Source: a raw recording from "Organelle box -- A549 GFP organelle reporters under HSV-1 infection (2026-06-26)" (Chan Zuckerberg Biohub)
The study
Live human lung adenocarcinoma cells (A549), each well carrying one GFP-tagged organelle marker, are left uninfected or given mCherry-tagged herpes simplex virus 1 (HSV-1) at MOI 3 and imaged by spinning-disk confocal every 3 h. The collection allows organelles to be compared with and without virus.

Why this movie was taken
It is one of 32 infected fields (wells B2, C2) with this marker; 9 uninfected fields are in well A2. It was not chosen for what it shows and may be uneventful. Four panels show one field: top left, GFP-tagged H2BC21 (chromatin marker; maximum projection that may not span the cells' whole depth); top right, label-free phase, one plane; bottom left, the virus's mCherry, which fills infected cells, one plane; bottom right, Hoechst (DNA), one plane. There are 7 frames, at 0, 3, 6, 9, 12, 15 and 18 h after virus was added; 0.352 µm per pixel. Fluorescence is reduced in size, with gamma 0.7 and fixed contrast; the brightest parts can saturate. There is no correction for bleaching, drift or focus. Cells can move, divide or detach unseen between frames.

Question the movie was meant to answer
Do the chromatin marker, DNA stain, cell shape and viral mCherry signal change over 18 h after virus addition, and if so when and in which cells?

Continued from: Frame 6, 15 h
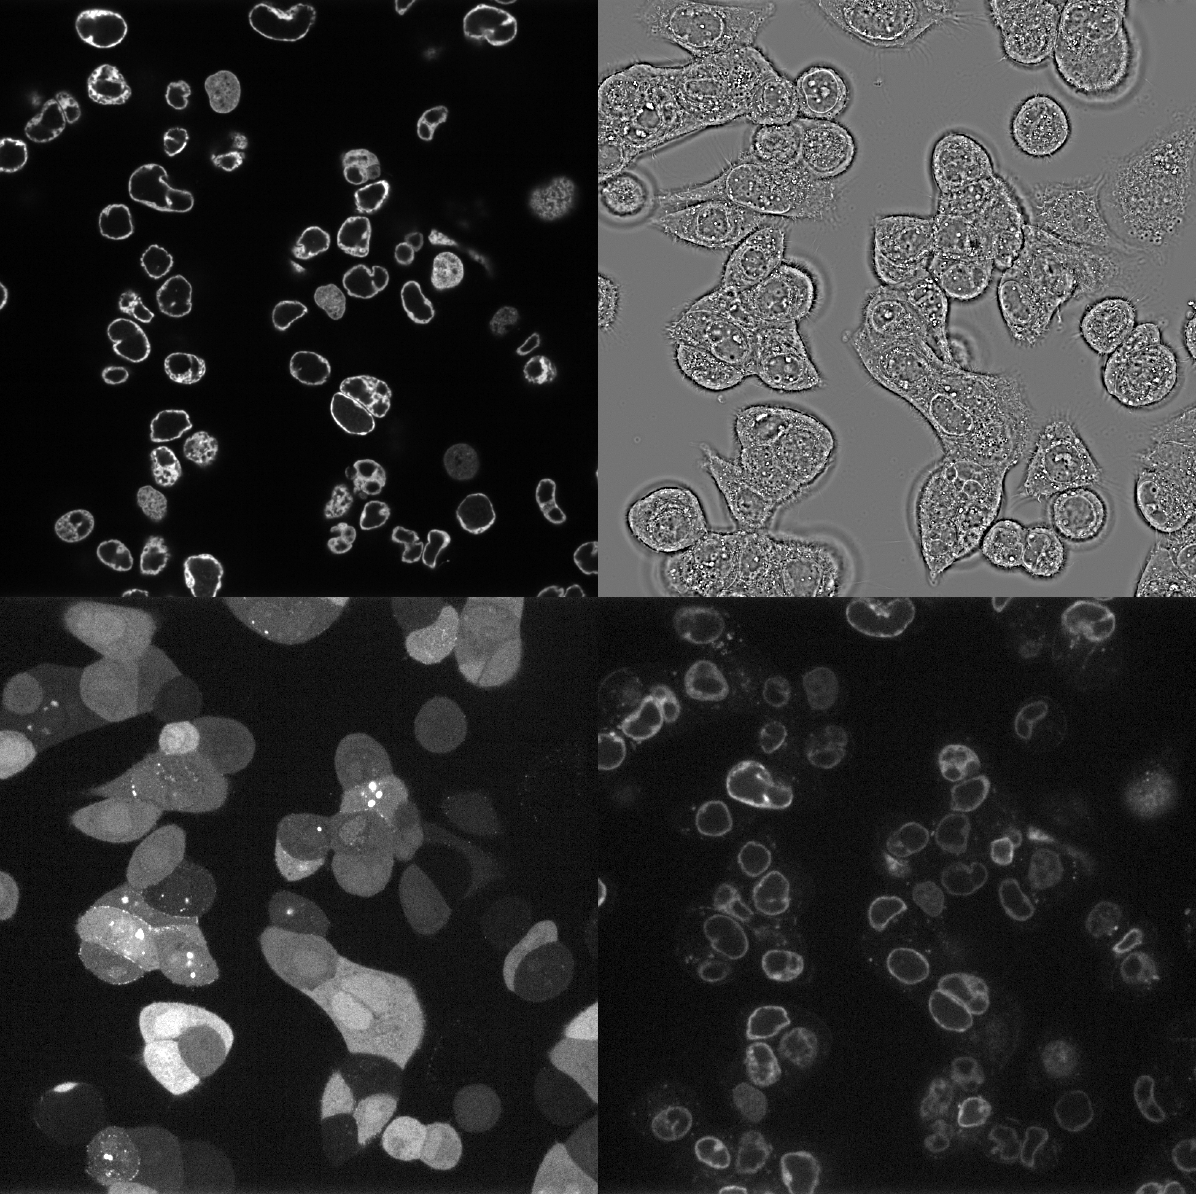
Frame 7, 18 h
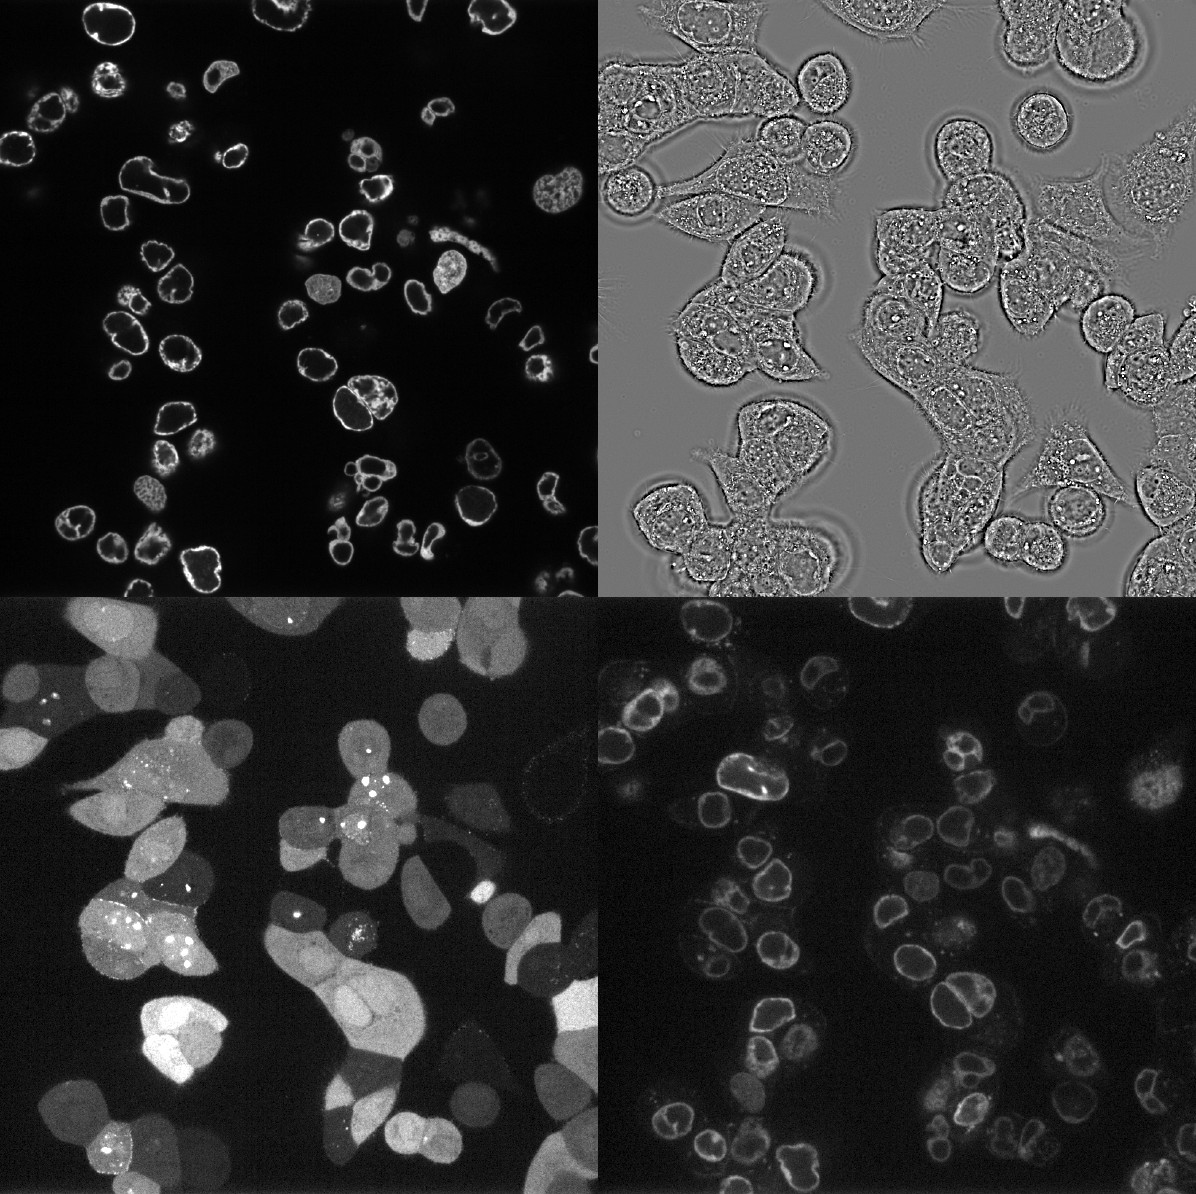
HSV-1 takeover is now reaching the last holdouts, and early-infected A549 cells are accumulating reporter more than they are breaking apart. The rounded cell beside the upper sheet and the isolated triangular cell both had ordinary nuclei and no diffuse mCherry at 15 h. Their H2B and Hoechst now surround large chromatin-poor areas, while diffuse mCherry has just become detectable and fine puncta dot the cell edge. The cell that rounded with weak mCherry at 15 h is now plainly positive, and its finely mottled nucleus has become a hollow crescent: a thin chromatin rim encloses it, and granular cytoplasm fills the concave side. Here reporter came before hollowing. Secondary infection is plausible this late but unproven; the edge puncta could be particles or debris from neighbours.

The large mottled nucleus now shows a sharper, coarse network, which favours early remodelling over focus alone. At least one mCherry-negative nucleus beside the central cluster still looks ordinary.

Older infections carry larger, brighter mCherry puncta, probably vesicles or aggregates. Most positives retain diffuse mCherry, suggesting intact membranes. A small, intensely mCherry-positive body without an obvious nucleus has appeared, perhaps a dying-cell fragment.

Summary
HSV-1 turns the A549 nucleus into a viral factory. From other work, small replication compartments coalesce into a large one while H2B-marked chromatin is displaced to the nuclear edge (PMC6832731). At 0 h most cells formed a patchy sheet of interphase cells with textured H2BC21 and Hoechst patterns and no mCherry. By 3 h the sheet was loosening, one cell was in mitosis, and only a few cells had doubtful mCherry. At 6 h a minority had clear mCherry and hollowed nuclei, while many cells, including mCherry-negative ones, had drawn into clusters. From 9 to 15 h, chromatin-poor pockets in several nuclei became one or two large cavities, probably through compartment merging, as new cells joined and early positives brightened. By 18 h most nuclei had chromatin confined to rims, septa or coarse networks, and nearly all cells carried mCherry. Some cells shrank or their nuclei fragmented, but most positives stayed attached and retained diffuse mCherry, so widespread lysis was not seen.

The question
Largely yes. Among measurable nuclei, those with large chromatin-poor areas rose from about 22% at 6 h to 38, 71, 82 and 77% at 9, 12, 15 and 18 h; mCherry-positive ones were 27, 64, 84, 92 and 94%. H2BC21 and Hoechst change together, and from 6 h no measurable hollow nucleus lacked detectable mCherry. Cell cover fell from 89% to 71% of the field by 9 h, then held, in mCherry-negative cells too. Three uninfected fields instead spread, showed almost no hollowing and no mCherry, and gained nuclei while this field did not, so the changes go with infection; all three come from one well. Hoechst dimmed in uninfected nuclei about as much, so its dimming is not evidence of DNA loss. Sampling every 3 h limits onset times.

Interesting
1. Detectable mCherry comes with or before nuclear hollowing. At 9 h about a quarter of nuclei were mCherry-positive but not hollow, and two other infected fields agree. Apparent exceptions had faint mCherry. I am fairly confident of this, but thresholds and out-of-focus light matter for the faintest cells. Faster imaging with labelled ICP4 or ICP8, with and without a viral polymerase inhibitor, would separate expression from compartment growth.

2. Onset is staggered by 12 h or more, even between neighbours. In Vero cells at MOI 5 reporter onset already varied by over 3 h (PMC5671993), and cell-cycle state, motility and local density help predict which cells express virus (PMC5676043). At a nominal MOI of 3, random uptake would leave about 5% uninfected, so the latest starters could also reflect secondary spread. The stagger is clear; its cause is not. Neutralizing antibody added after entry would limit extracellular spread, and mixing two reporter viruses would help trace cell-to-cell spread.

3. Fine mCherry puncta outline a few otherwise nearly mCherry-negative cells from 15 h, most clearly the cell with the large mottled nucleus at 18 h. They could be attached virus-derived particles, vesicles or debris from neighbours. Confidence is low. Capsid and glycoprotein staining with z-stacks, or correlative electron microscopy, would distinguish these.

